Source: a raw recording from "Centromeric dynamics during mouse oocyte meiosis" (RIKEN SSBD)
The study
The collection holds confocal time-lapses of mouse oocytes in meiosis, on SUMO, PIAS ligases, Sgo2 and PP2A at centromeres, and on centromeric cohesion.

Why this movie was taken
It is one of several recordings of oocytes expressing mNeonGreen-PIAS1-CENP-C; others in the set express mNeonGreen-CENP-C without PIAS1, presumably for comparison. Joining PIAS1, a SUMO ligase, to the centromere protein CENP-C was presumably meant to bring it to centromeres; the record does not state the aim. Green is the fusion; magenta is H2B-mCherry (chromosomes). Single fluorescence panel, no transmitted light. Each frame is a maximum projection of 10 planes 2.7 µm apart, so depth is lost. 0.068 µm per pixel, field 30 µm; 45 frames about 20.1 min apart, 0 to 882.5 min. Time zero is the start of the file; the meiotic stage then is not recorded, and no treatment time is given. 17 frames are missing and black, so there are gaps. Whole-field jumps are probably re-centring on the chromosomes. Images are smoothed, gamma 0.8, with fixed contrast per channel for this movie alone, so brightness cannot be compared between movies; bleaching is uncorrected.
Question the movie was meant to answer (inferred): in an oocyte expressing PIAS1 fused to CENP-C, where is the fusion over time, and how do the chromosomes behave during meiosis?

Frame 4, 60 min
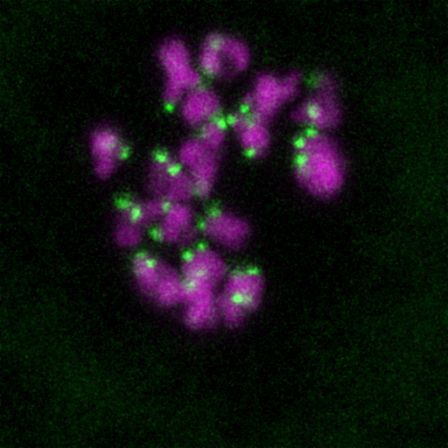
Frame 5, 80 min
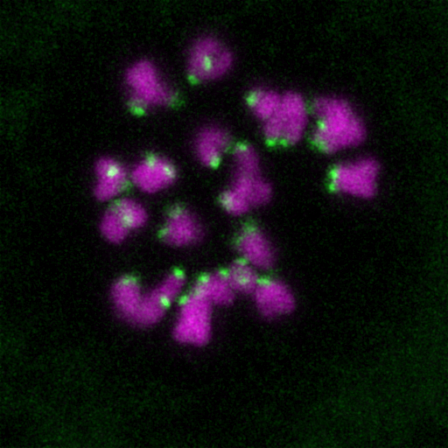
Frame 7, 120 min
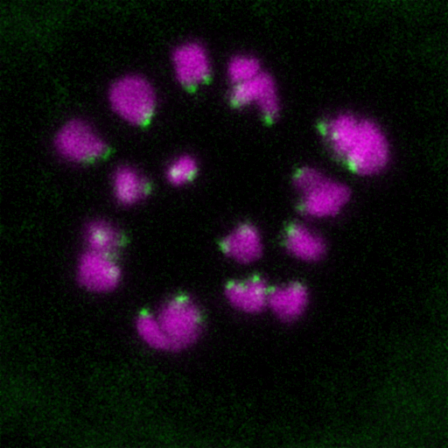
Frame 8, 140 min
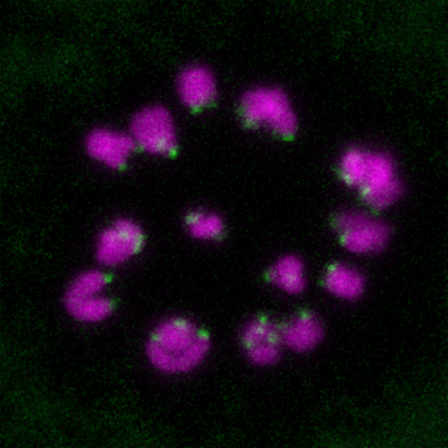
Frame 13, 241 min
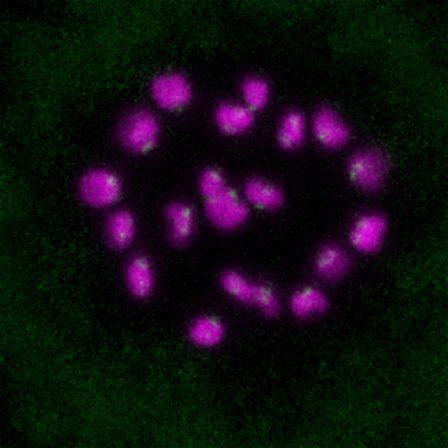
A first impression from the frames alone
PIAS1-CENP-C is progressively lost from centromeres during prometaphase I. Seen: bright discrete foci at 60-80 min become weak by 241 min and faint by 361 min on essentially every bivalent, while H2B stays bright. Known from the earlier notes' comparison, not these frames: CENP-C without PIAS1 keeps bright foci. Inference: the SUMO ligase may destabilise its own anchor by self-SUMOylation, SUMO-dependent extraction or degradation, or by modifying neighbouring centromere proteins. Alternatives are bleaching of a poorly exchanging pool, competition from endogenous CENP-C, or expression differences.

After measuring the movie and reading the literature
SUMO-ligase-tagged centromere protein fades in egg meiosis
In three of three mouse egg cells, green centromere dots of CENP-C joined to the SUMO ligase PIAS1 faded almost to background as meiosis proceeded, while in three of three cells with CENP-C alone they dimmed only partly; why is untested.

The cause is untested: the dataset has no ligase-dead fusion, no inhibitor, no total-protein measurement and no record of light dose. What follows is a confirmed fading with an inferred mechanism.

CENP-C sits at the base of the kinetochore and is less mobile in mitosis than in interphase (chicken cells; PMC8942963), so a tagged copy might be expected to stay through meiosis I. In three of three oocytes a copy carrying the SUMO ligase PIAS1 did not. Scaled to each movie's own peak, foci in the main movie fall to 0.57 at 120 min, 0.27 at 240 and 0.16 at 401, then to the noise floor at division; all three fusion oocytes end at 0.02-0.11. Three of three oocytes with CENP-C alone end at 0.31-0.78.

The difference is less clean than it first looks. Two fusion oocytes, both recorded on 171226, fade deeply before anaphase; the third, L2, still holds half at 376 min (0.74 in its date-matched control) and loses most around anaphase. Controls also dim. H2B drops at division in main and L2, so depth or edge effects add to that step. Only one control, L7, is known to divide, and its foci halve afterwards; the late comparison therefore really rests on one control.

Could the projection have made it? Ten planes 2.7 µm apart can miss foci, and maximum projection reports peaks. The controls were projected alike, H2B is steady in main to 421 min, and L19 fades in side view, so this can be a part but hardly the whole. Bleaching is a poor main cause: 1-2% per frame in two controls, 5-13% in the fusion oocytes, though laser settings are unknown. Gaps in the files limit timing.

One further comparison bears on mechanism. In L7, CENP-C floods chromatin at telophase I (0.09 to 0.83 of peak focus). The well-sampled fusion oocytes, main and L2, show only small rises, at most 0.11; L19 has missing frames there. If fusion had only been released intact, a return would be expected, so I infer depletion of the usable pool, at about 45%. PIAS1 is a known RNF4 target (PMC5703878). Against this route, work on SENP6 found CENP-C leaving centromeres without being destroyed (PMC6981222) and no support for proteasomal loss of centromere proteins (PMC6726658). A bulky, unstable or weakly expressed fusion would also fade.

Nothing readable reports this fading, but the source paper could not be opened. Given what is known of PIAS1 turnover, I call it a new case of a known kind, in an engineered protein. Its practical use is a caution, for these three oocytes: little fusion is detectable at centromeres after anaphase I.

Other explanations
1. Activity-independent, about 25%: a large, unstable or weakly binding fusion, outcompeted by endogenous CENP-C, or lower expression. For: both fast faders (171226) have late cytoplasmic green several-fold that of same-date controls relative to foci, which would mean dimmer foci if the haze is autofluorescence (inference); L2, with cytoplasm close to its control's, fades slower. Against: L2 still ends at 0.02 against 0.43-0.51 in L14, but L2 divided and L14 did not.
2. SUMO-dependent extraction without destruction, about 20%. For: SENP6 loss removes hyper-SUMOylated CENP-C without lowering cellular levels (PMC6981222). Against: no large telophase return, though modified protein might not bind.
3. Bleaching as main cause, about 5%: L1 and L14 lose 1-2% per frame against 11-13% in main and L19 and 5% in L2; the L7 fit (7%) is distorted by an edge-cut telophase frame. Light dose is not recorded.
4. Division rather than PIAS1: explains part of the late difference, since L14 and probably L1 do not divide and L7 halves after telophase. It cannot explain the pre-anaphase loss in main and L19.
5. Projection, depth or orientation as main cause, about 5%: planes 2.7 µm apart can miss foci, maximum projection reports peaks, and H2B drops at division. But controls have the same projection, H2B is not lost before anaphase in main, and L19 fades in side view.
6. Display scaling: fixed within each movie; only self-normalised ratios were compared.

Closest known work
NEAREST, passages read: PMC5703878: RNF4 targets SUMOylated PIAS1 for proteasomal degradation; autoSUMOylation is the authors' inference. Same: PIAS1 removed through SUMO. Differs: human cultured cells, no centromere tethering, no oocyte. What is left as new: only the observed fading of a PIAS1-CENP-C fusion in three meiotic oocytes.
PMC6981222 (passages read): SENP6 loss hyper-SUMOylates CENP-C and removes CENP-C and other centromere proteins without lowering CENP-A/CENP-C levels. Differs: protease removal in human cells.
PMC6726658 (passages read): SENP6 knockdown depletes CENP-C and other CCAN proteins from chromatin; proteasome inhibition did not support the degradation route there, which speaks against my leading mechanism for CENP-C itself.
PMC10172491 (review, passages read): polySUMO drives centromere-complex turnover.
PMC5222697 (passages read): worm PIAS GEI-17 autoSUMOylates and assembles the oocyte ring complex; the passages read report no loss of a tethered ligase.
PMC8942963 (passages read): CENP-C less mobile in mitosis than interphase in DT40, but the recovery plateau is still 0.62, so exchange is not zero.
PMC10721191 (passages read): CENP-C exchange in Drosophila oocyte prophase.

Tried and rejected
First pass (30 strongest difference-of-Gaussian peaks against a 99th-percentile null) gave the same ordering but poor late contrast; replaced by core-minus-annulus with a matched null. Summed green over the chromosome area rejected: in maximum projections it mixes in cytoplasm and clipped pixels. Cytoplasmic green as proof of release rejected as undecidable. L7 fitted half-life (200 min) rejected: edge-cut telophase frame. Diffuse chromatin green falls in early prometaphase in both constructs, so it is not PIAS1-specific. First draft said H2B does not fall; corrected, because it drops at division in main and L2. First draft counted three fusion oocytes at telophase; narrowed, because L19 has a gap there. The last search, on RNF4 and PIAS1, was refused.

